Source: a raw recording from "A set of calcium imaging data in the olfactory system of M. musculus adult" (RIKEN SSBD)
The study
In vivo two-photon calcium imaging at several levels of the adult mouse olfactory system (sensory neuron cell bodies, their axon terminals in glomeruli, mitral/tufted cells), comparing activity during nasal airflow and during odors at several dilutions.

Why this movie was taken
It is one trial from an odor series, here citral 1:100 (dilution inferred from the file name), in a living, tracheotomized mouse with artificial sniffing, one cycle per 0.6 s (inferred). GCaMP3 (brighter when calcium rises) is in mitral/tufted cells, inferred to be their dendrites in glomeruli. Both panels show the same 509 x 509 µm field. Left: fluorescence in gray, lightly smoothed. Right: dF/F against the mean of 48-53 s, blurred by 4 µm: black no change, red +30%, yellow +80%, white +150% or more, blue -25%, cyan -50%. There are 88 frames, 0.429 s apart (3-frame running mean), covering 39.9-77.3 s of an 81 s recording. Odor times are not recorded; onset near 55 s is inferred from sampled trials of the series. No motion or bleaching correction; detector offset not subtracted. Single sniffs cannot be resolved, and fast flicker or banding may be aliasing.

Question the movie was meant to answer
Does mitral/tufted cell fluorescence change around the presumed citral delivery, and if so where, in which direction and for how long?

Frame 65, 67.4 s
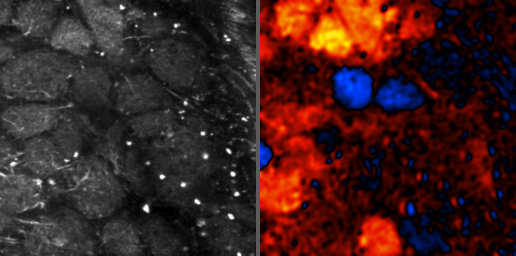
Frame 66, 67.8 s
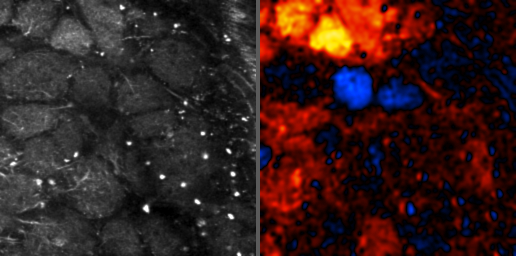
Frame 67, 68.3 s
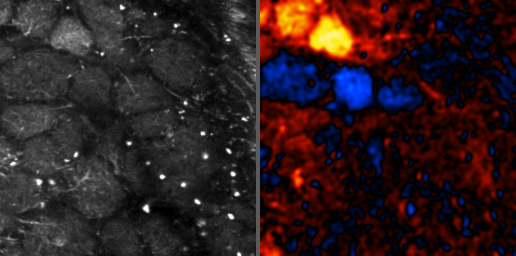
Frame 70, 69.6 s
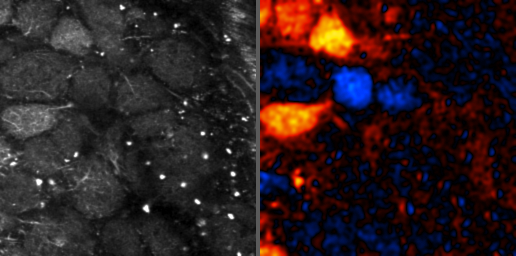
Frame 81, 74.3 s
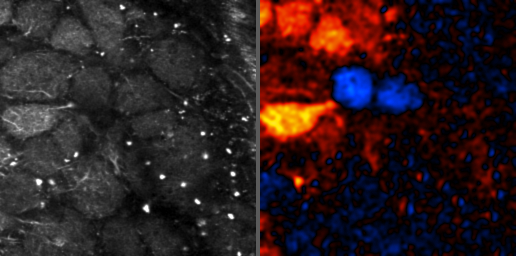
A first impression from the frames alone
A second, sustained activation starts about a second after the apparent offset. Seen: it responds with the others, falls to about +14% at 68.3 s, then climbs from 68.7 s to about +75% by 71-72.6 s and is still near +65% at the end. A short post-inhibitory rebound would not last this long given GCaMP3 decay, so calcium entry must continue. Inference: sensory neurons leaving depolarization block or saturation as citral falls, release from inhibition, or network-maintained activity. Its sensory input could be continuous, with the tuft merely unmasked.

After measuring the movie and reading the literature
One glomerulus switches back on after the smell
In three of three citral trials of one mouse brain field, 1 of 16 measured regions of output-neuron dendrites dims when its neighbours switch off, then brightens again about a second later and stays bright for at least 8 seconds, more strongly than in the later part of the smell response; why is not known.

What could not be tested comes first. Odor timing is inferred, and no blank, other dilution, concentration trace or sensory-terminal movie of this field was available. The cause of the late activation is therefore untested.

What is seen is clear. The flattened glomerulus brightens with its neighbours at about 55.4 s, peaks at +110% and sinks to about +36%. When neighbours switch off (half-fall about 67.5-67.9 s) it drops to +12% at 68.3 s, climbs to +67% at 71-74 s and is still at +55% when the clip ends. Two more trials repeat it: troughs +6% and +7%, late levels +63% and +70%, half-rise within 0.04 s across all three. That is 3 of 3 trials, but one field and one inferred stimulus. Of 16 regions outlined by hand, only this one ends above its own plateau in every trial; one other, the big glomerulus above, dips below baseline and rises weakly.

It is not an imaging or processing artefact. Shifts are at most 0.4 pixel and puncta are stable. All thirds of the tuft behave alike, and the signal follows a thin process leaving it. Undivided gray values show the same sequence, and a 3-frame mean cannot make an 8 s rise.

Neighbours mostly fall with time constants of 0.3-0.7 s, so a brief rebound could not hold the signal; continuing calcium entry is the supported inference.

I lean (about 40%) to inhibition during strong citral, then unmasking of residual or ongoing drive. The onset collapses fast, and faster collapse loosely accompanies a larger late rise across 14 regions. That correlation is post hoc and weak. Against it, four regions collapse about as fast or faster in most trials with little or no late rise, and onset is no earlier than in neighbours. Sensory-neuron block predicts a rise directly from the plateau, yet the signal first falls. A long network rebound is possible, but the two suppressed regions do not overshoot. Three silent strong responders make a full second citral pulse unlikely; a residue, contaminant or flow step is not excluded.

The record says nothing of this, and the probable source paper was not in the collection; its Fig. S4A-B may plot this trial. The nearest paper opened, PMC3578271, reports OFF responses in 2% of responding glomerular regions. What remains new is the ON, dip, sustained-rise sequence in one mitral/tufted tuft. An 'odor afterimage' paper that I recall could not be read. I rate this a repeatable new example of a known kind.

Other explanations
1) Sensory-neuron depolarization block or saturation relieved as citral falls (about 20%). For: fast onset collapse, late sustained recovery. Against: the simple form predicts a rise straight from the plateau, but the signal first falls to near baseline in 3 of 3 trials. Untested: no terminal or dilution data.
2) Network-maintained activity or long rebound without residual odor (about 20%). For: duration; dip then overshoot in the big glomerulus. Against: the suppressed regions supp1 and supp2 show no overshoot (0 of 2).
3) Second odor pulse, contaminant or flow change at valve switching (about 15%). Three strong responders (bl_bright, bot, below) do not re-activate in 3 of 3 trials, which speaks against a full second citral pulse. A weak residue, contaminant or flow step that drives only this glomerulus is not excluded, and repeating in every trial would be expected of it too.
4) Motion, focus, bleed-through, or display and averaging artefact (below 5%). Against: checks.

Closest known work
Nearest opened: PMC3578271 (passages). In vivo imaging of juxtaglomerular neurons; OFF responses in 3% of responding cells and 2% of 91 responding glomerular regions; rebound firing in 4 of 7 inhibited neurons. Same: calcium rise at odor end, in a small minority. Differs: the OFF rise is described as transient, in dye-loaded juxtaglomerular neurons. What is left as new: the ON, dip, then sustained second rise in one mitral/tufted tuft.
PMC11908152 (preprint, passages): non-monotonic mitral/tufted glomeruli explained by inhibition; read across concentrations; no post-offset rise in the passages read.
PMC6397952 (passages): mitral/tufted cells responding to concentration decrements; single-sniff spiking, not sustained calcium.
PMC8059884 (passages): glutamate signals returning slowly after offset; no second rise in the passages read.
PMC4219419, PMC5719977, PMC8474650, PMC8275716, PMC5890244 (passages), PMC4585128 (opened, searched words absent): nothing closer in what was read.
Not readable: ids I tried for Lecoq 2009 and for Patterson 2013 'odor afterimage' (the latter recalled); the afterimage paper may already report lasting post-odor activity.

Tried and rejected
Motion or focus: rejected. Glare from neighbours: rejected as cause of the rise; a small share in the dip depth is not excluded. Baseline or dF/F artefact: rejected on undivided gray values. Full second citral pulse: made unlikely by three silent strong responders. Early onset as a sign of high sensitivity: negative. Fast collapse as sufficient cause: negative, four regions collapse about as fast or faster in most trials with little or no rise. Deconvolution suggested drive to 77 s, but is noisy and depends on an assumed decay. One exponential fit (below, main) failed and was ignored. Search for other late risers: one joined region (flat plus big) and one small interglomerular patch.

